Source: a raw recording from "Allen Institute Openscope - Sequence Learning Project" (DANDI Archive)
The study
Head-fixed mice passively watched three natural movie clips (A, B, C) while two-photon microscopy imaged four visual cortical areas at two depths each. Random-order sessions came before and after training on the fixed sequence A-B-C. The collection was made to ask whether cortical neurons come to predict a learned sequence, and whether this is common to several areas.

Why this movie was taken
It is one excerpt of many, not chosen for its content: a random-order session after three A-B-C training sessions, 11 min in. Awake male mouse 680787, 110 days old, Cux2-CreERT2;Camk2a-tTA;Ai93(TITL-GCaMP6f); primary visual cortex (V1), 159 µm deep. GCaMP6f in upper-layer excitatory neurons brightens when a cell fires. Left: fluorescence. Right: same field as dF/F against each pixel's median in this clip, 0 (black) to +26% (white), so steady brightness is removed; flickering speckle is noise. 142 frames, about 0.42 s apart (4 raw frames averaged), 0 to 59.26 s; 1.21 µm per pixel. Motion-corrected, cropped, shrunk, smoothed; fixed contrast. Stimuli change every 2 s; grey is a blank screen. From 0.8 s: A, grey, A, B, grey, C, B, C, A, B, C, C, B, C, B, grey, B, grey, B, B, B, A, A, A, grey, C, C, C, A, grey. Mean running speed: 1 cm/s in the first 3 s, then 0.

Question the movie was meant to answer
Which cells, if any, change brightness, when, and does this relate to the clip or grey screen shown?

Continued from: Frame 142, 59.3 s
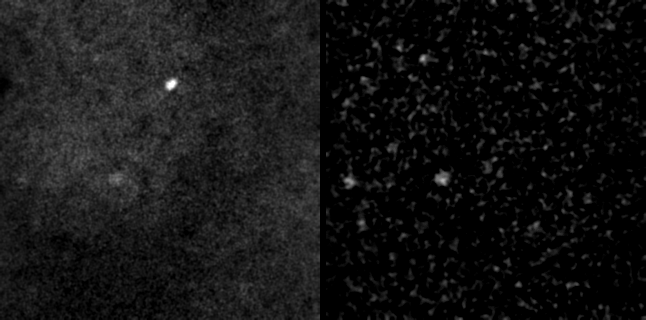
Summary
Upper-layer V1 excitatory neurons combine visual input relayed through layer 4 with local and feedback input. Spiking lets calcium in, GCaMP6f brightens, and the signal fades as calcium is cleared. In this movie most cells stayed quiet and a few fired briefly; in mice like these, one or two spikes often go undetected at population scale (PMC8060029), so quiet does not mean silent. Most events cleared within about a second. The largest were at 0.0 s (a cell beside a steadily bright body), 13.9, 30.7, 37.0 and 58.8 s. Some neurons returned at the same point of a clip: one near the end of B throughout the movie, and a pair at the end of A at 6.7 and 58.8 s. Others, such as the cell beside the bright body (0.0, 2.9 and 12.2 s), fired without a clear tie to the screen. A diffuse signal rose and fell by up to about 3% across the whole field. It averaged about 1% lower under grey than during clips and tended to rise in mid-B and fall near its end, with no measurable sideways movement or blurring of the tissue. Visually driven neuropil probably contributes.

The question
Yes for a few cells. The clearest neuron brightened 1.4 to 2.1 s into B: clearly at 8.4–8.8, 14.3–14.7, 30.3–31.1, 34.5–34.9, 40.3–40.8 and 42.4 s, weakly at 38.7 s, and only marginally in the B clips at 18.8 and 24.8 s. It did not clearly fire in any other clip. Its reliability exceeded the 99th percentile of shuffled clip labels searched over the whole field. It responded whether B followed A, C, grey or B, so it follows the current clip's scenes, with variable size. A site cut by the field's edge fired 1.1 to 1.5 s into most B clips (20.2, 26.1, 34.0, 39.9–40.3 s; weakly at 14.3 and 30.3 s). A neuron fired 0.6 to 1.1 s into B at 13.4–13.9 and again at 33.6 s. Hints for A are weaker: the end-of-A pair responded in two of seven A clips, and one neuron in mid-A at 43.3–43.7 and 47.5 s. Another neuron was active around three of six returns from grey (4.6, 10.9, 32.8 s). Grey mostly quieted the field; the activity at 59.3 s was fading from the end of A. One short excerpt with random order cannot show sequence prediction.

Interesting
1. The end-of-B neuron and one of the end-of-A pair may have had these preferences before training. In an excerpt of the same field 14 days earlier, with no A-B-C training on record, cells at the matching positions fired at the end of three of eleven B clips and three of five A clips. If they are the same cells, training did not create these responses. Clip tuning: confident for the B cell; identity across days: moderately sure, as depths differ by 12 µm. Match cells in three dimensions and compare full-session averages before and after training.

2. One body stays bright throughout, and a similar body sits in the same place in sessions one and two weeks earlier. It could be overfilled with sensor, unhealthy or tonically active; nucleus-filled GCaMP cells respond less in other work (PMC9699699). Its persistence is fairly certain, its cause is not. A high-resolution z-stack would show whether the nucleus is filled; histology or targeted recording would test health and firing.

3. The diffuse signal follows the screen. It was also about 2 to 3% lower under grey in two other excerpts from this mouse. Neuropil carrying visual input is likely, since in other V1 work it is reliably driven and coherent over at least 200 µm (PMC5519560), but arousal and small axial movement were not measured. Average it over the full session, with pupil size and a calcium-insensitive marker as controls.

